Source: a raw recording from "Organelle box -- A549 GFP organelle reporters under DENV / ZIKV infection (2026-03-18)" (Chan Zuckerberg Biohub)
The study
Live A549 human lung adenocarcinoma cells, each well carrying one GFP-tagged organelle marker, were imaged in 3D every 6 h on a spinning-disk confocal, in wells given dengue virus or Zika virus and in two uninfected control wells. The collection allows one marker to be compared across these conditions.

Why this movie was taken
It is one of 9 fields from dengue well C4 with the ATG101 marker; Zika (well D4, 9 fields) and control (wells A4 and B4, 17 fields) counterparts exist. It was not chosen for what it shows and may be uneventful. Left: GFP-ATG101, a marker for autophagosome formation sites, as a maximum projection that may not span the whole cell depth, gamma 0.7, brightest parts may saturate. Right: label-free phase, one plane, reconstructed from brightfield. Scale 0.353 µm per pixel. Only 4 frames, at 0, 6, 12 and 18 h after the first; filming began a few hours after virus was added, exact delay and dose not given. No channel reports which cells are infected. Cells can move, divide or detach unseen between frames. Bleaching, drift and focus are uncorrected. Fields of one well may overlap and are not independent replicates.

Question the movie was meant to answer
Do the amount and distribution of the ATG101 signal, or the cells' number and shape, change over 18 h in a dengue-virus-treated well, and if so how?

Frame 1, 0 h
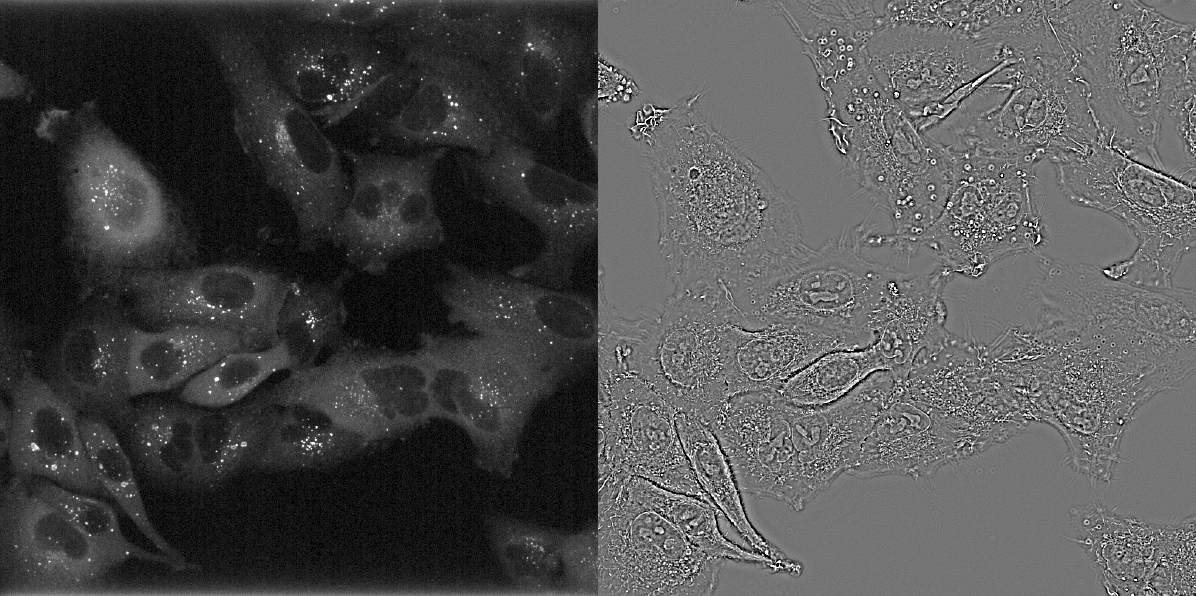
These A549 lung epithelial cells carry GFP-ATG101, a subunit of the ULK1 complex (ULK1, ATG13, FIP200, ATG101), which starts autophagy. Known from other work: ATG101 stabilises ATG13, and when nutrient signalling through mTORC1 falls, the complex gathers from the cytosol onto ER-associated sites where new autophagosomes form, usually for minutes. Dengue virus replicates on remodelled ER and can both induce and subvert autophagy, so the experiment asks whether this machinery or the cells' health changes over 18 h.

At this first time point most ATG101 is a diffuse cytosolic pool largely excluded from nuclei, and nearly every cell also carries bright puncta, often clustered on one side of the nucleus. Some are probably active initiation sites; the largest may instead be reporter aggregates or autofluorescent lysosomes, which one frame cannot separate. Cells differ in diffuse level, and one tall, isolated cell is brightest, from higher expression or greater thickness.

The cells are attached and spread in a subconfluent sheet, with clear nucleoli and some apparently multinucleate or lobed nuclei. Several upper cells hold round, refractile vesicles, perhaps vacuoles or lipid droplets. No widespread rounding or detachment is evident, and because the puncta could be basal, they do not identify infected cells.

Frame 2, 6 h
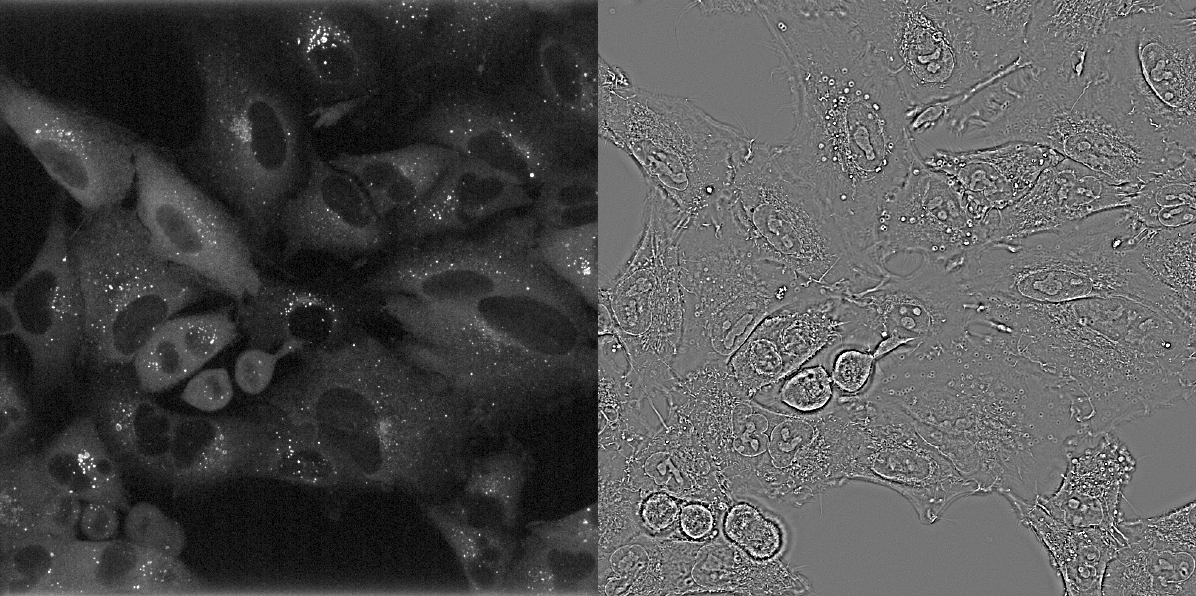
The sheet is growing quickly: cells spread and divide, roughly halving the bare area from about 26% to 13% of the field, while the ATG101 pattern is largely unchanged. Where the bright, isolated cell stood there are now two flatter neighbours with high diffuse ATG101. They may be its daughters, but a similarly bright cell already reached into view beside it at 0 h, so one may simply have crawled in. Both are somewhat dimmer than the first cell was, so its brightness probably came from thickness as well as high expression.

The bright spindle-shaped cell lower down has given way to two small, rounded cells, and at the lower left lie another rounded pair and a doublet still pressed together. Their pairing, smooth outlines and, in some, visible nuclei fit recent division with incomplete respreading, although early virus-induced rounding cannot be excluded. The cell beside the central pair now holds two nuclei where there was one, so it too has probably divided its nucleus, with no clear boundary between the halves. The rounded cells hold few bright puncta, the doublet almost none. Elsewhere, ATG13 and WIPI2 imaging shows initiation repressed in mitosis and restored after division (PMC7138195), but sharing puncta between daughters, or tall cells extending beyond the imaged depth, would look similar.

Most spread cells keep juxtanuclear puncta, which increase only about as much as cell cover does. One upper cell retains a fine-grained patch beside its nucleus, suggesting a lasting compartment or repeated assembly there. No widespread loss is evident.

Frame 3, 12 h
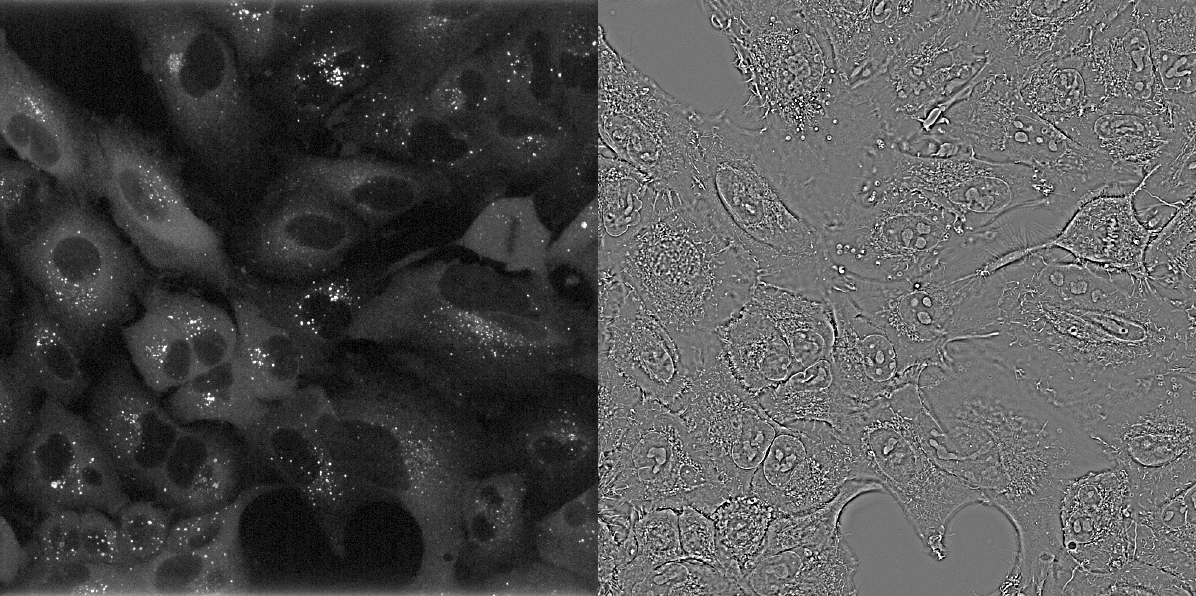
The cells are still dividing and closing the sheet, now with somewhat more conspicuous ATG101 puncta in several of them. At the right, one angular cell appears to be in metaphase: a dark bar excludes its otherwise even ATG101, a matching chromosome plate shows in phase, and thin retraction fibres tether it. ATG101 fills the cell because the nuclear envelope has broken down, and its scarce puncta fit restrained initiation in mitosis.

The central rounded pair from 6 h has apparently respread into flat neighbours, now with clustered puncta, which supports recent division over virus-induced rounding. At the lower left, where the other rounded cells lay, small cells remain compact and only partly spread, yet bright puncta already surround their nuclei. Puncta therefore probably re-form or regroup after mitosis before spreading is complete.

The dim central cell keeps its perinuclear puncta, now brighter and more numerous. Such bright spots beside so little diffuse ATG101 could mean strong recruitment, but also aggregates or autofluorescent lysosomes; focus may contribute. The upper cell's fine-grained patch persists, favouring a lasting compartment. Spread cells have roughly halved the lower gap, without widespread loss; a dengue effect remains unproven.

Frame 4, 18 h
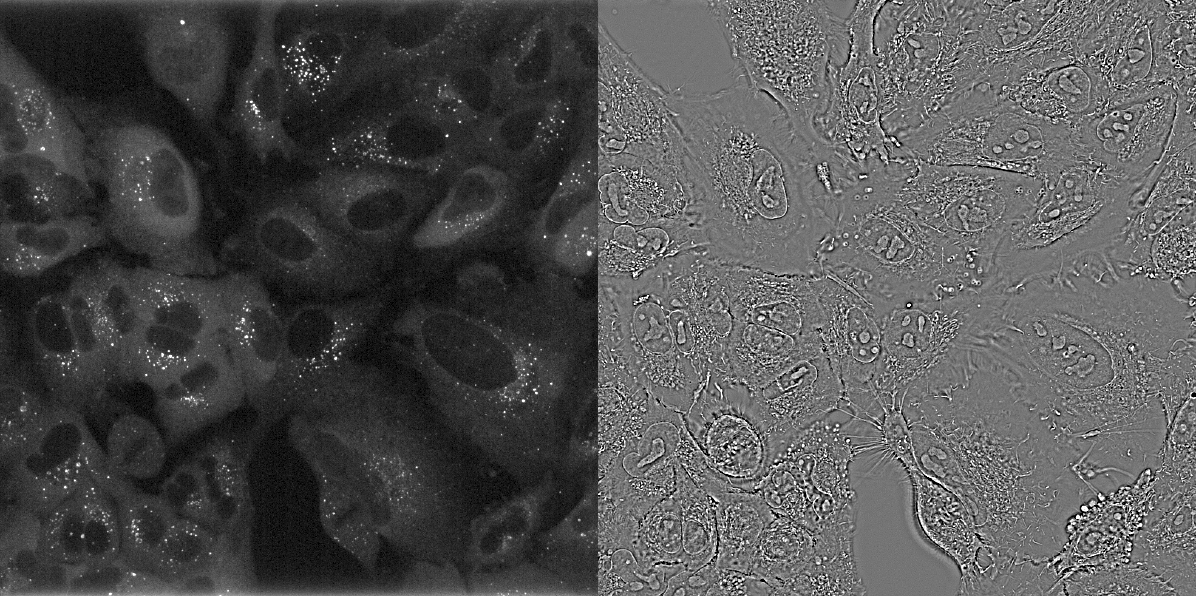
The sheet keeps moving, dividing and filling in, and ATG101 puncta rearrange within cells rather than rising across the field. Where the metaphase cell stood, a flat interphase cell with similarly high diffuse ATG101 excludes the reporter from its nucleus and carries puncta along one side. It is most simply a daughter, again fitting puncta returning after mitosis; its sister is uncertain. At the lower left another cell, about 20 µm across, has rounded and is probably in metaphase: a dark bar crosses its otherwise even ATG101, which has almost no bright puncta. This second probable metaphase repeats the 12 h pattern and shows that cells still divide late in the movie.

The dim central cell's bright clusters have become a looser arc on another side of its nucleus, so they are not fixed in place, though moving lysosomes or aggregates remain possible. The upper cell's fine-grained patch is no longer evident. If this is the same cell, its nucleus is now hazy and has no outline in phase, so it has probably thickened or left the focal plane, and the loss says little about how long the patch lasts.

Along the lower gap, an elongated cell has probably drawn back from its neighbours, trailing retraction fibres, while the other side of the gap has closed. A ragged, blebby lower-right cell may be stressed, but a narrow, bubbly cell lay near there at 6 h and similar cells occur in uninfected wells. Without widespread loss or an infection readout, no dengue effect is established.

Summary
ATG101 belongs to the ULK1 complex, which, from other work, gathers from the cytosol at ER-associated sites to start autophagosomes. Throughout this movie, spread A549 cells hold a diffuse cytosolic ATG101 pool, largely excluded from interphase nuclei, plus puncta often clustered beside the nucleus. At 0 h the cells form a gapped sheet. By 6 h a bright cell has been replaced by two bright neighbours, daughters or one of them an arrival, and small rounded pairs with few bright puncta have appeared. By 12 h the central rounded pair has apparently respread into flat cells with clustered puncta, the lower-left ones are still compact but carry puncta again, and another cell is probably in metaphase, with ATG101 filling it except over the chromosome plate. By 18 h a flat cell with excluded nucleus and puncta stands there, most simply a daughter, and a second, rounded cell is probably in metaphase. Cells grow more numerous and bare area falls from about 26% to 4% of the field, although one lower cell retracts. Puncta rearrange within cells; whether they mark active initiation, aggregates or lysosomes remains unresolved.

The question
The movie answers this partly. The cells changed more clearly than the marker: from 0 to 18 h they became more numerous and filled most of the open space, while some rounded and apparently respread (6 to 12 h). One ragged cell at 18 h may be stressed, but similar cells occur in uninfected wells and widespread loss is absent. Bright ATG101 puncta rose by about 30% in total, mostly by 12 h, but cell cover rose equally, so their number per covered area hardly changed. By the same count per covered area, three uninfected fields fell by about 10 to 30%, while two other fields of this dengue well fell by 8% and rose by 30%. These ranges overlap, the fields differ in starting density, and only one dengue well exists. Focus, bleaching and cell turnover could hide or mimic small changes. Whether dengue altered anything is therefore not established, and infected cells are unidentified.

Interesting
1. Rounded or mitotic cells carry few bright ATG101 puncta (6, 12, 18 h), while probable daughters carry them later. Initiation may pause in mitosis, as reported with ATG13 and WIPI2 (PMC7138195), although another study finds that mitotic ULK1-ATG13 phosphorylation promotes autophagy (PMC7282624). Rounding may instead disperse or hide puncta. Moderate confidence in the pattern, low in the cause. Test: image every few minutes through the whole cell depth with a chromosome marker, WIPI2 and LC3, with and without bafilomycin.

2. The dim central cell repeatedly pairs weak diffuse ATG101 with bright puncta (0 to 18 h), strongest at 12 h, assuming it is the same cell. This could mean strong recruitment, aggregates or lysosomal autofluorescence. Low confidence. Test: FIP200 or ATG13 co-staining, LysoTracker, untagged cells, and photobleaching to measure exchange.

3. Round refractile vesicles, conspicuous in upper cells at 0 and 6 h, seem sparser by 18 h, though small groups remain. If they are lipid droplets, they may be consumed; dengue triggers lipophagy in liver cells (PMC3185800). Low confidence, since phase shows one plane and cells move. Test: BODIPY and LC3 in live 3D, then staining for viral NS3, compared with uninfected and autophagy-deficient cells.

